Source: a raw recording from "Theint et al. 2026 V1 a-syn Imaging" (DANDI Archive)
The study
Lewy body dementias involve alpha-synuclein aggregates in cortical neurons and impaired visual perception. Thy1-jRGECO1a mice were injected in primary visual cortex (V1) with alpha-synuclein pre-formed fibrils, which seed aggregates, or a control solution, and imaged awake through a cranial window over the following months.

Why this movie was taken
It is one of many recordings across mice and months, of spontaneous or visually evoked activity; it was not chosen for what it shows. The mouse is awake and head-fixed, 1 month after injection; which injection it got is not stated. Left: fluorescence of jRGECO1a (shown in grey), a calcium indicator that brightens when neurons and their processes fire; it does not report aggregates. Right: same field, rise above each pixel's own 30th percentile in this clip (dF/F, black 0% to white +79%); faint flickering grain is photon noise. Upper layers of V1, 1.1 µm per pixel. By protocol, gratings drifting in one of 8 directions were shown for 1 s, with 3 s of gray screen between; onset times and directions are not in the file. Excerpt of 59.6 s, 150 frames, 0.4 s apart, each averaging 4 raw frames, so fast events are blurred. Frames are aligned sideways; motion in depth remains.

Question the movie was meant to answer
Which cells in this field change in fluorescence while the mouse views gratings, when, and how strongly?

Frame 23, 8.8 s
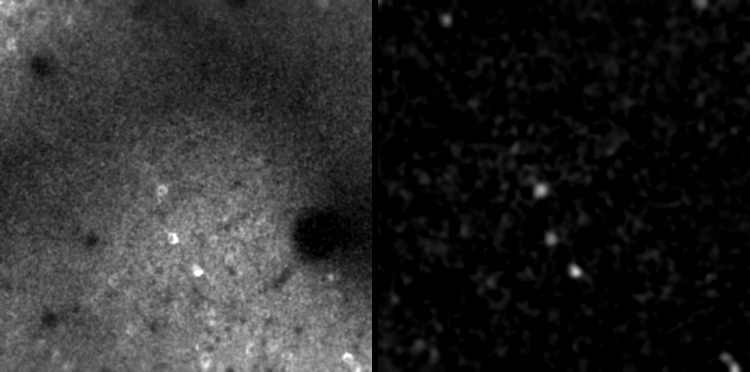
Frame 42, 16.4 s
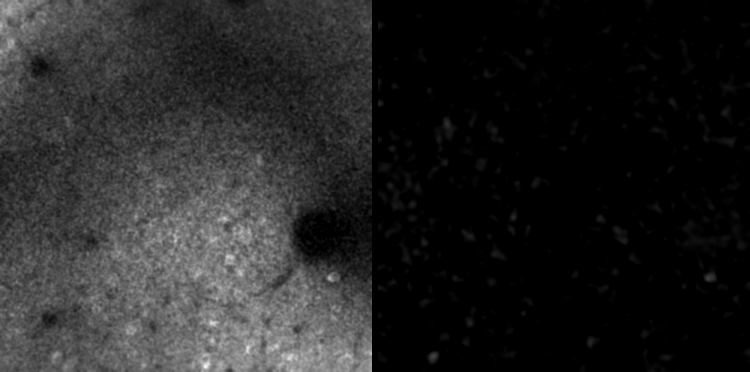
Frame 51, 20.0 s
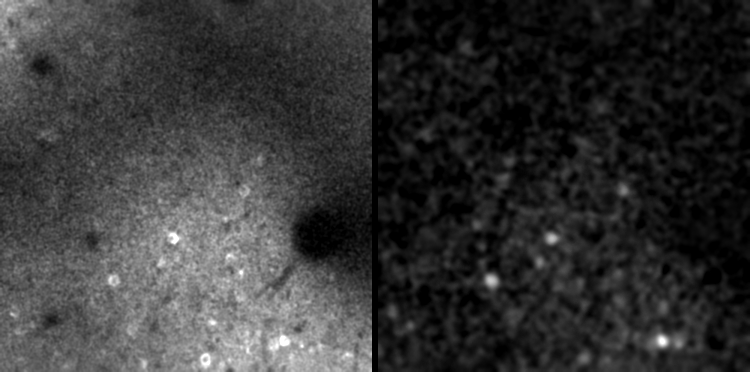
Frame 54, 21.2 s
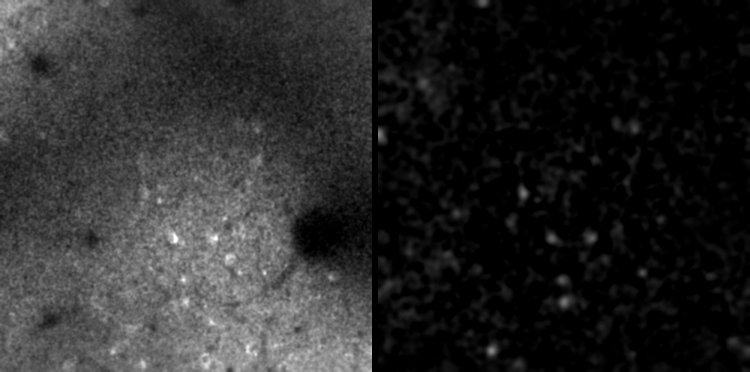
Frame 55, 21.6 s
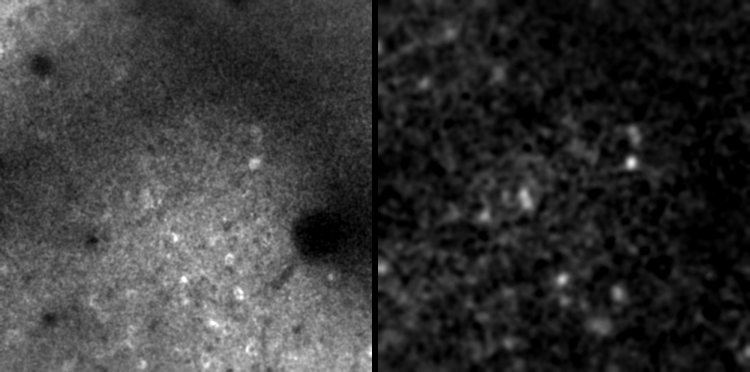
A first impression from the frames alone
The shared neuropil lift is often double-peaked, with the second peak about 1.6 s after the first. The notes discuss this only for 43.6 s, but their times give several pairs: 6.4/8.0, 18.4/20.0, 34.4/36.0, 42.0/43.6, 54.0/55.6 s and, more loosely, 45.6-46.0/47.6 s. Most pairs are split by a short dip, and the second peak often carries different leading somata, for example two left-central cells at 20.0 s and the saturating left-central neuron at 43.6 s. The grating lasts 1 s, so a simple ON plus OFF response would give a shorter gap. Inferred alternatives are a delayed OFF or recurrent rebound, or one longer response cut in two by a brief stimulus-evoked depth movement. The spacing is coarse at 0.4 s per frame and the pairs were picked by eye.

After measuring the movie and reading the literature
Field brightens every 4 s; double peak weak
In this mouse the imaged patch of visual cortex brightens in step with the 4-second stimulus cycle, and in 10 of 14 cycles it shows two peaks with a dip between, but random traces of the same smoothness give nearly as many, so a second neural response is not shown.

What could not be tested comes first. Grating onsets are not in the file and the clip averages four raw frames into each 0.4-s frame, so neither an ON/OFF sequence nor a fast dip can be aligned to the stimulus. No depth reference exists.

The reader noticed that neuropil often brightens twice, about 1.6 s apart. As description this holds: 10 of 14 cycles have an early and a late peak with a dip of at least 2 points, at phases 2.0-2.4 and 3.6-4.0 s for the listed pairs. The underlying lift follows the 4-s protocol period (p=0.001). That lock appears in 3 of 4 grating movies and 0 of 2 spontaneous clips.

As evidence for a second response it is weak. Surrogate traces with the same spectrum give such counts often: p=0.07 at this phase, 0.53 when the phase is searched. The average dip of 1.5 points is negative in 12 of 14 cycles, but p is 0.36 after correction for choosing the bin, 0.037 without. No other movie shows a significant double-peak count, although the 4-month movie of this mouse slightly exceeds one null on prominence.

Cells give no support for new leaders at the second peak. Two of 104 differ, with one expected. All 104 together, relative to their surroundings, show no dip (4 of 14 cycles negative, p=0.53). Raw soma brightness does tend to dip (11 of 14, p=0.06). Surround subtraction removes anything shared, so a common dip remains possible.

Depth movement is neither shown nor excluded: no texture change is found at the dip. Seven falls of at least 10 points in one frame occur here, and four then stop abruptly, faster than a 390 ms half-decay suggests. Similar falls occur in other movies, including one of two spontaneous clips. A non-calcium part is plausible, its source untested.

Averaging, 4-s excerpting and alignment could not create the 4-s lock, which is absent from spontaneous clips processed alike (inference). Averaging could blur or merge faster peaks, and the rigid alignment leaves depth motion.

A by-product is firmer. Somata lock to 4 s in four of four grating movies: 19 of 104, 20 of 95, 17 of 77 and 34 of 195, against rotated-cycle maxima of 4-7; 0 of 73 in spontaneous clips. Of cells chosen on even cycles, 32 of 36 keep their phase on odd ones. This is expected for visual neurons.

Late V1 reactivation after flashed gratings is already known (PMC4537103). Nothing new is established here.

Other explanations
(1) Two neural volleys, ON plus OFF or late rebound (about 20%). The needed test, averaging on onset and offset at 10 Hz, cannot be run. For: locked somata fall into two phase groups in four of four grating movies, centres 1.5/3.0, 0.2/2.5, 1.4/2.9, 1.4/3.5 s. Against: here these groups are the neuropil trough and the lift, not the two peaks. Two groups were imposed by the clustering, and their ON/OFF identity is inferred.
(2) Brief depth movement splits one response (about 15%). The needed test, a depth reference, does not exist here. For: very fast edges. Against: no reproducible texture change at the dip (split-half r -0.02 to 0.04 against neighbouring bins); the same test finds 0.13-0.18 between lift and trough, though active cells may contribute. Image similarity in deep negative frames is close to that expected from fewer photons. In-plane shift is within error. A small or purely dimming movement is not excluded.
(3) Monitor light: not supported. Absolute slopes are 0.61 in dim and 1.50 in bright tissue, proportional to brightness; the vessel core is near the display floor and is a poor extra check.
(4) Residual about 5%: blood-volume or arousal change; no channel tests it.

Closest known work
PMC4537103 (Funayama 2015; opened, keyword passages) is nearest: in awake mouse V1 a grating flash evokes an early transient and a long-delayed reactivation lasting about 2 s, by patch clamp and calcium imaging. Same: early then late activity. Differs: brief flashes, long gaps, orientation-selective late responses in cells; here 1-s gratings by protocol, a neuropil double hump not beyond chance, and onset unknown. Left as new: nothing established.
PMC5519560 (opened, keyword passages): visually driven neuropil in mouse V1 is strong and more reliable than somata; no double peak in the passages seen.
PMC4846379 (opened, keyword passages): jRGECO1a half-decay 390 ms in V1.
PMC7318612 (abstract opening in search only): axial motion artefacts in awake imaging.
PMC11444237 (abstract opening in search only): early and late V1 waves in report tasks.

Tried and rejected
Monitor light. In-plane drift at the dip. Different somata at the second peak. Excess of 1.6-s spacings. My first count of 5-6 double-peaked cycles covered only the listed pairs and is replaced by 10 of 14. The uncorrected dip p=0.003 is replaced by the corrected test. The absence of a dip in 8 lift-locked cells is not used as main evidence: selecting by 4-s lock favours single-peaked cells; their dip is +0.058, SEM 0.032, p=0.09. Raw within-cycle similarity was replaced by phase-matched controls. A block-by-block fold failed with a script error. Not testable: onset alignment, 10 Hz frames, grating durations, depth stack, body or eye movement.

